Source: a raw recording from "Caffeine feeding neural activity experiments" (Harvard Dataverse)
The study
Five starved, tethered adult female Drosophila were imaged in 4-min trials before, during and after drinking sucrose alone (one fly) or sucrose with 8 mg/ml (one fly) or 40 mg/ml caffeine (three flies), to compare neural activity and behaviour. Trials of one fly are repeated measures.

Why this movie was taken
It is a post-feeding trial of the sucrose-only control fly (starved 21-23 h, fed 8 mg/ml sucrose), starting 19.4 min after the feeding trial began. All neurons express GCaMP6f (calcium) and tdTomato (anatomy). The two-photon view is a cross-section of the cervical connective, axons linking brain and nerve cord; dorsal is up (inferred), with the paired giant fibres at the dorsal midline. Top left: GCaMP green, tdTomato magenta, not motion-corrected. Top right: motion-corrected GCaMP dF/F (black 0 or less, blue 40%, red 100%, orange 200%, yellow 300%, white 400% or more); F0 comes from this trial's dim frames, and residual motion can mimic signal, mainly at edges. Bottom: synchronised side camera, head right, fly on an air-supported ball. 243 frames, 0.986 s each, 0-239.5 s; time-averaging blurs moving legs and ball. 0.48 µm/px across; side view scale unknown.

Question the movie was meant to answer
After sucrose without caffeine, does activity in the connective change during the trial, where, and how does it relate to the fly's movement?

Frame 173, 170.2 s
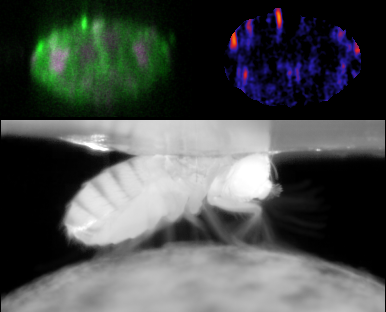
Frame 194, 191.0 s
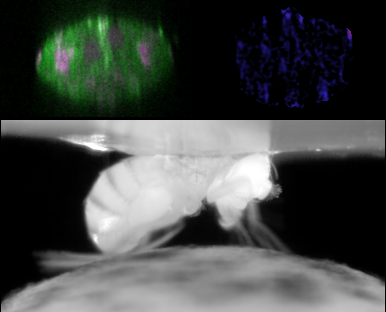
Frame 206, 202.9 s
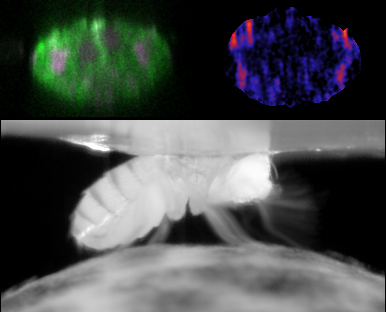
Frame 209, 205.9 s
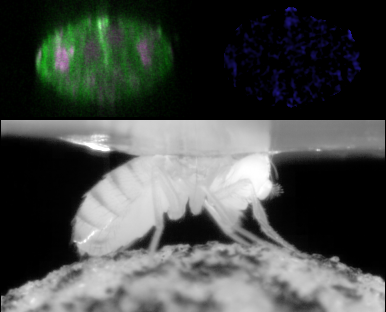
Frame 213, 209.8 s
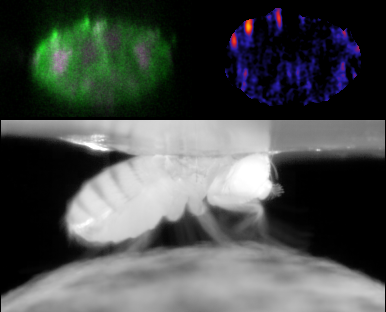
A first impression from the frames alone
Midline-adjacent axons fire almost alone outside ordinary stepping. Seen: this focus is near 100% at 193-198.9 s with the dorsolateral axons nearly quiet, and flares with other axons weak at 19.8 and 35.6 s, yet has vanished at 202.9 s when both dorsolateral groups are active. GCaMP more than doubles for a much smaller tdTomato rise, so calcium is likely. Inference: it carries a signal separate from the stepping population, perhaps backward motion, ball pushing, stopping or a switch between actions; the 19.8 and 199.9-200.9 s peaks both lie at behavioural transitions.

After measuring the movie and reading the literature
A midline-side nerve fibre tracks abdomen height
In one fly, a small bundle of nerve fibres beside the midline of the neck usually lights up with walking, is also somewhat brighter when the abdomen is higher (two of two recordings), and once stayed bright almost alone for about eight seconds while the fly moved the ball with its abdomen bent and its hind legs stretched back.

What could not be tested comes first. Turning was not measured: my estimate of ball yaw failed its synthetic controls. The axons are unidentified, and the isolated bout is a single event in one fly.

The fly alternates between walking and rest, and most dorsolateral axons of the connective brighten with each walking bout. A compact focus left of the bright midline streak does something partly different. In frames 196-203 it sits at 66-148% dF/F while lateral axons are at 0-10%; by frame 206 it is at 3% and the lateral axons are near 100%. The green/red ratio rises from 1.59 in frames 191-194 to 2.99 while tdTomato goes only from 51 to 58, so this is mostly calcium. A local search in the raw panel finds the left lateral axons as dim as at rest.

The title goes too far. The focus is alone in 12 of its 82 active frames, four events, and in 0 of 72 in the sister trial. It otherwise follows ball motion (r 0.54 and 0.67). At 19.8 s its neighbour is equally active; at 35.6 s the ball is moving.

During the bout the abdomen is bent, the hind legs trail and the ball turns. In the two frame pairs that could be matched, its surface moved tailward, as in forward walking, against backward motion.

With ball motion removed and the bout excluded, the focus rises with abdomen height in 2 of 2 trials (r 0.31, 0.43), also with lateral axons removed (0.27, 0.42) and in the ratio (0.33, 0.43), but not in tdTomato or the neighbouring focus. An abdomen template transfers between trials (0.45, 0.47). Against a clean abdomen code: dorsolateral axons share part of it (0.24-0.29), the focus is off in 191-194 with the abdomen up and on at frame 21 with it down, and in the sister trial's 12 bent-abdomen frames all axons are active. The measure was chosen after seeing maps from both trials, and body lift or lighting may be shared causes.

Could processing have made it? One-second averages hide the order of events and individual steps; dF/F below zero is clipped to black; F0 is per trial; registration can warp edges. The raw-panel ratio argues against these for the rise itself, less firmly for silence on the right.

PMC9605690 already shows walk-, turn- and rest-tuned axons in this cross-section. What remains new is small: a posture correlation of one paramedian group. Rear camera, ball yaw, all trials and sparse lines would decide it.

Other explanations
1. Turning axons, with abdomen bending and foreleg posture as part of the turn. For: the focus is one-sided; the near foreleg is often folded under the head when it is high (by eye, not counted). Against: nothing measured; yaw not measurable here. 0.35, overlapping the best explanation.
2. Same walking population with indicator decay. Against: focus rises during 195-203 while lateral axons stay near zero; ball plus all other axons explain R2 0.47 and 0.67. Note 0.67 means most of its variance in the sister trial is shared. 0.08.
3. Motion or registration artefact. Against: ratio 1.59 vs 2.99 with tdTomato 51 vs 58. For: tdTomato does rise. 0.04.
4. Backward walking. Against: the ball surface moves towards the tail in the 2 frame pairs of the bout that could be matched (197 to 198, -60 to -63 px in three patches, best match 0.95; 200 to 201, -49 to -59 px, 0.71-0.87; chance 99th percentile 0.77). Other pairs could not be matched. 0.05.
5. Stop or switch signal. Against: 8 s inside one behaviour, most activity within walking. For: frame 21 is a stop, and 203-204 is a change of posture. Not tested as a regression. 0.08.

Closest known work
Nearest paper opened: PMC9605690 (Aymanns et al. 2022, passages). Same cross-section, descending neurons only. It reports walk-encoding axons across the dorsal connective, turn-encoding axons with ipsilateral enrichment, rest-encoding axons close to the giant fibres, and no neuron best encoding rare 'posterior movements', though walk-encoding ones also encoded them. Same: dorsal axons with different tuning in locomotion. Left as new: only a modest abdomen-height correlation of one paramedian group, and one isolated bout, in pan-neuronal data.
PMC9411199 (passages opened): source paper, no such axon in what was read.
PMC10076225 (abstract only; a check used a wrong id): ascending neurons convey self-motion and behavioural state.
PMC12778575 and PMC12279373 (abstracts only): descending steering neurons; leads for the turning rival.
PMC10356611 (abstract only): oviDN calcium and egg-laying; no match tested.

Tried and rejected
Ball rotation axis from blur: first version degenerate, second failed synthetic controls. Foreleg-image decoding added little (r 0.69 to 0.74 one way, 0.73 to 0.73 the other). Abdomen-curl template: positive partial r with the focus (0.30 in both trials, bout excluded) but also with DR in the sister trial (0.41), and high at 191-194 when the focus is off. Its whole-trial fits predict the bout poorly. Wide-window ratio was contaminated by neighbouring axons; replaced by a fixed window. A check used the wrong regressors for the main movie in its posture statistics (coding error); only a check is used for those. The curl template could not be compared in other flies because framing differs. Wrong paper opened in a check.

